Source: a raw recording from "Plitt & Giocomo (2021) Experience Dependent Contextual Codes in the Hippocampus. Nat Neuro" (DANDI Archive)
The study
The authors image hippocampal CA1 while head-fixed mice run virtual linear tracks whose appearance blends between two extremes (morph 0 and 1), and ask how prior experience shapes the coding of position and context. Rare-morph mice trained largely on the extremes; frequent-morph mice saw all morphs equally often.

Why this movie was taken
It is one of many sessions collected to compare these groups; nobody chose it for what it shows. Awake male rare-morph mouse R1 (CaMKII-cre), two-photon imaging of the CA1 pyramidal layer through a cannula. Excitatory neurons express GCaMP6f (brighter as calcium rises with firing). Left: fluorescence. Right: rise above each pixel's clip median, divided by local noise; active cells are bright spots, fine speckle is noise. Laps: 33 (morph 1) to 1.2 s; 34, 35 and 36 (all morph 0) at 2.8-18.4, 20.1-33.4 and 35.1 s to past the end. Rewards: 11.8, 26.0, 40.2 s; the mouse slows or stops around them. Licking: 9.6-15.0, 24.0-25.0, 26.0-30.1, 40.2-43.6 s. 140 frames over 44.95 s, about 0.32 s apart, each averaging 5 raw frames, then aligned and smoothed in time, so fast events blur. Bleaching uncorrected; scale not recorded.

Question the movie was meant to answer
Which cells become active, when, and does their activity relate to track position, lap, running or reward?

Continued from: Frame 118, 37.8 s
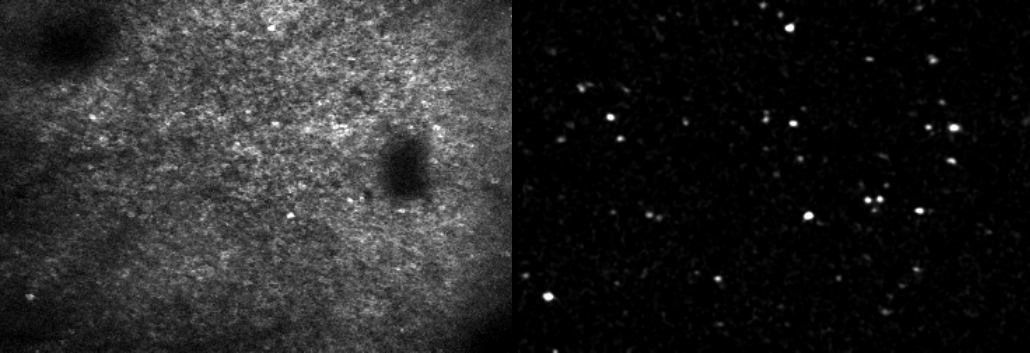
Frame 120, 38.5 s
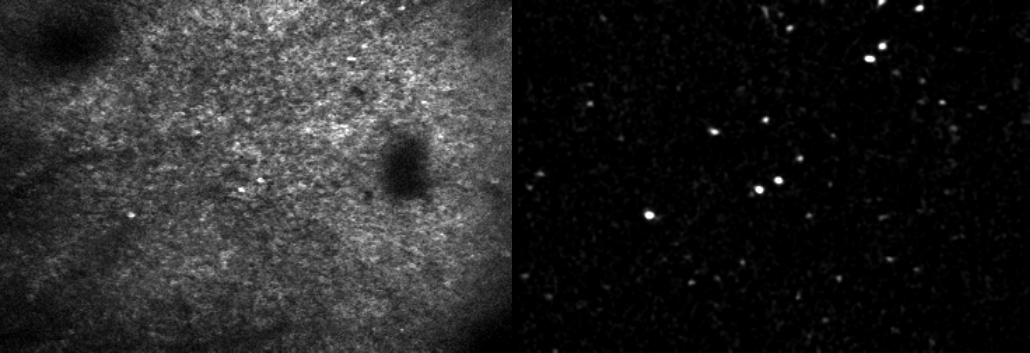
CA1 exchanges nearly its whole strong set within about 0.7 s and ends with fewer active cells, as the mouse reaches about 170 cm, well before the middle of the 450 cm track. The two close neighbours below the vessel, which rose together, also fade together and are gone by 38.5 s, so their shared timing now covers both onset and offset, as expected if they had similar fields.

The new group assembles in steps. An elongated cell above the vessel and a distant one, both faint at 37.8 s, are strong by 38.2 s and hold, while the first cell's neighbour joins only at 38.5 s. Two other neighbours, weak at 38.2 s, strengthen together by 38.5 s. One of them is a cell of the diagonal row that fired at about 130-145 cm in laps 34 and 35, so it is either a carry-over with a shifted peak or has a new field; most of its present companions were silent here then. One cell between them and the vessel peaks at 38.2 s and is already dimming, probably a short burst.

The staggered turnover shows that the different set active in this lap is itself ordered in time, as a coherent map would be, rather than a disorganised burst. Licking and reward are still 1.7 s away, so only anticipation of them could contribute.

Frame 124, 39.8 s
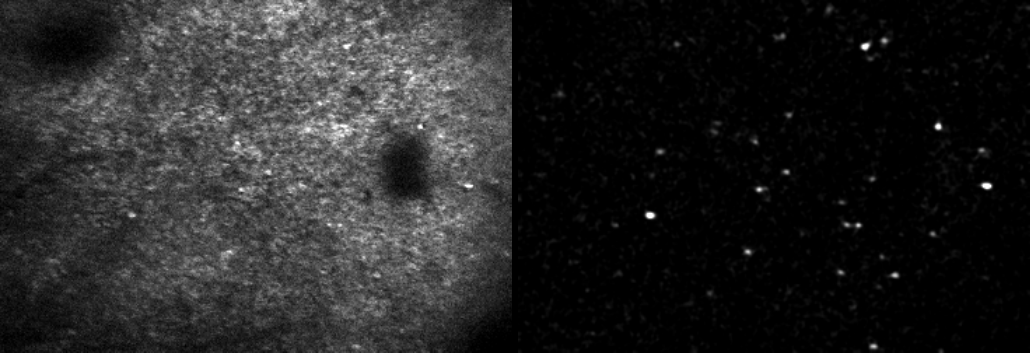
CA1 moves into another set as the mouse slows and comes up to the lap 36 reward site at 239 cm; the number of active cells falls only modestly before delivery. Above the vessel, activity passes through a cluster of adjacent somata: the elongated cell fades by 39.1 s, its neighbour is joined at 38.8 s by a touching cell that outlasts it, and a fourth takes over by 39.8 s. Such a local relay could reflect closely spaced, offset fields, probably by chance: a large two-photon study found neighbouring CA1 place cells no more alike in tuning than distant ones [PMC12933062].

The two neighbours that rose together at 38.5 s separate here: one is weak by 39.1 s, while the other lasts to 39.5 s. The distant cell stays bright throughout, probably through sustained spiking.

Almost none of these cells fired at this position in laps 34 or 35, so the switched map still holds at 210-240 cm. Beyond the vessel, a cell near the field edge builds from 39.1 s, a candidate pre-reward cell. Another, at the vessel's upper edge, appears only at 39.8 s, close enough to the 40.2 s reward and licking that temporal smoothing leaves its trigger uncertain.

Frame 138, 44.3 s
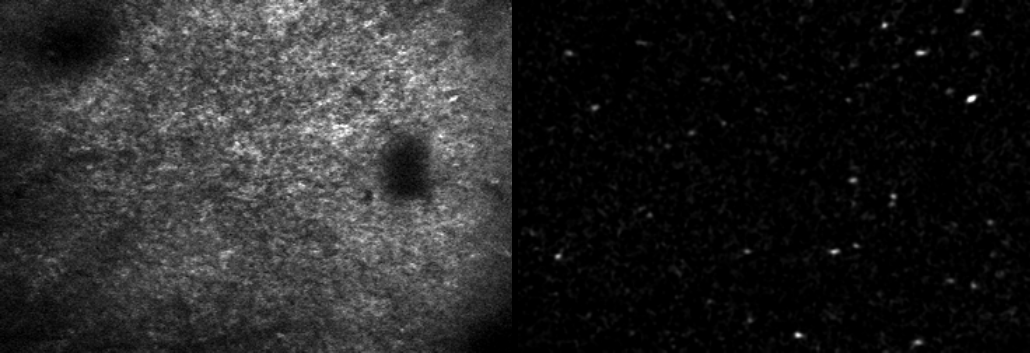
CA1 empties again as the mouse consumes its third reward, leaving a few cells that persist or fire repeatedly, then begins to recruit others as licking ends. Around delivery (40.2 s), the cell building near the field edge fades by 40.4 s while two cells below the vessel strengthen, then become faint by 41.4 s. By 42.7 s only two somata stand out.

One, above the vessel, is bright by 41.4 s and remains so to 43.7 s, nearly vanishing by 44.3 s. Holding over 2 s implies repeated spiking, and the mouse stands still near 238 cm for most of it. The cell was silent at the first two rewards, so it is not a general reward cell; it may mark this place or stop within the map now active. The other is the vessel's upper-edge cell seen just before reward: it peaks at 40.4 s, is faint from 41.4 to 42.0 s, then fires again at 42.7 s, so delivery alone does not explain it. It too was silent at the earlier rewards.

After licking stops at 43.6 s, a different cell toward the field edge dominates by 44.3 s among several weaker ones. All three laps thus rebound near licking offset, and here again the mouse is moving off.

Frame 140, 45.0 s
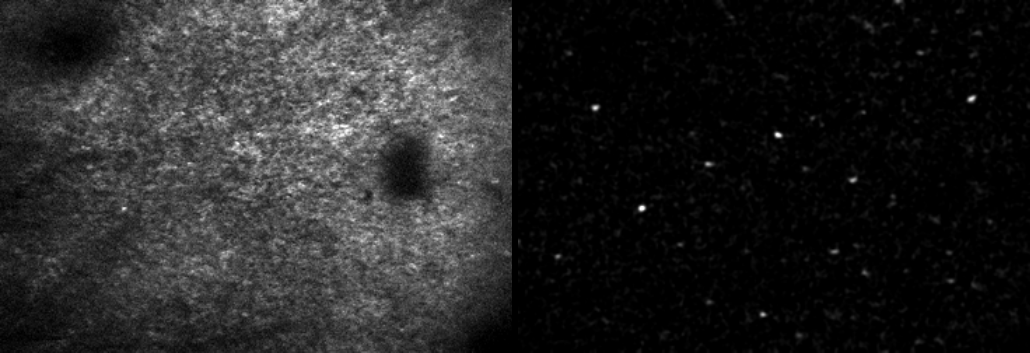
CA1 keeps rebuilding its active set after licking as the mouse moves on from about 250 to 275 cm, and cells of the lap 34-35 map begin to reappear. Several weak cells seen at 44.3 s fade by 44.6 s, and the dominant cell toward the field edge dims by 45.0 s. Two cells far from the vessel, one faint and one essentially silent at 44.3 s, are strong by 44.6 s and hold. One of them fired near 280 cm in lap 34 and at 246-286 cm in lap 35, and a third cell now brightening is the one that fired near 285-290 cm on both. The match is partial, about three of ten strong cells, but none of the cells active around the lap 36 reward had matched at all, so the earlier map may be returning after the stop.

The other of the two, and one strong by 45.0 s between them and the vessel, were active in the lap 35 rebound, about 100 cm further along. They follow renewed running more closely than place, or have more than one field.

Overall, the clip shows a place-linked sequence repeated over two morph 0 laps and abandoned early in the third. It cannot say why, because nothing recorded here separates a change in the scene from an internal switch.

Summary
CA1 pyramidal cells fire sparsely. Each burst lets in calcium that GCaMP6f reports for about a second, so the active set shows which cells fired recently. That set changed almost completely within a second or two throughout the clip. In laps 34 and 35 (both morph 0) the change followed the same order: the same start cells (3.2 and 20.7 s), the same diagonal row, the same two cells approaching 280 cm, the same late-track cells, and many of the same gap cells afterwards. This is a sequence of place fields. The start ensemble came back a third time as lap 36 began (35.6-35.9 s), but by 36.5 s, some 70 cm along, it gave way to a largely different and about twice as numerous set, which held until the reward. This resembles a switch to another hippocampal map within a lap labelled morph 0.

Activity thinned around each reward as the mouse stopped, before delivery in lap 34 and mainly after it in laps 35 and 36. A few cells persisted or fired repeatedly during licking. As the mouse moved off again the population rebounded (15.5, 31.7 and 44.3-45.0 s). Excitatory drive and local inhibition presumably shape this sparseness, but neither was imaged.

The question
The movie answers much of it. Position is the best predictor across laps 34 and 35: most cells recur at matching places early and late on the track. One cell fired near 285-290 cm on both laps, 5.9 s into one and 10.0 s into the other, which separates place from elapsed time. Rewards fell at different places (334, 283 and 239 cm). The two cells at the lap 35 reward had fired at the same place in lap 34, 50 cm short of its reward, and no common group appeared at all three rewards, so delivery itself recruited no shared set here. Running matters too: only a handful of cells are active when the mouse stands still.

Lap and context are only partly answered. Of 27 cells active at the end of lap 33 (morph 1), one or two fire at the ends of laps 34 and 35, which fits separate maps, but morph 1 covers only 1.2 s. Lap 36 shows that the label does not fix the map. In another session from this mouse, a morph 0 and a morph 1 lap shared little activity while running, so a change of this size is what a context switch can look like.

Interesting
1. The lap 36 switch. Until 35.9 s most active cells match laps 34 and 35; at 36.5-38.5 s almost none do, and near 275 cm, after the reward stop, a few return. Confidence is high that the ensemble differs and low about why: a scene difference hidden by the label, or an internal switch, perhaps to the morph 1 map. Test: recover what was displayed on lap 36 and compare its population activity by position with all morph 0 and morph 1 laps of the session.

2. One cell above the vessel stays bright from 41.4 to 43.7 s while most others are quiet, yet it was silent at the two earlier rewards. It may encode this stopping place in the map then active, or rest. Confidence is high that it is not a general reward cell, low about its cause. Test: move or omit rewards and record local field potential, including ripples.

3. Two close cells below the vessel rise and fall together (37.5-38.5 s), whereas adjacent cells above it relay activity (38.2-39.8 s). Across all cells in the clip, apart from those close enough to share signal, near pairs were hardly more correlated than distant ones, as in a large study of CA1 place cells [PMC12933062], so chance is likely. Test: compare pairwise correlation with distance over the whole session, after excluding signal contamination between neighbours.

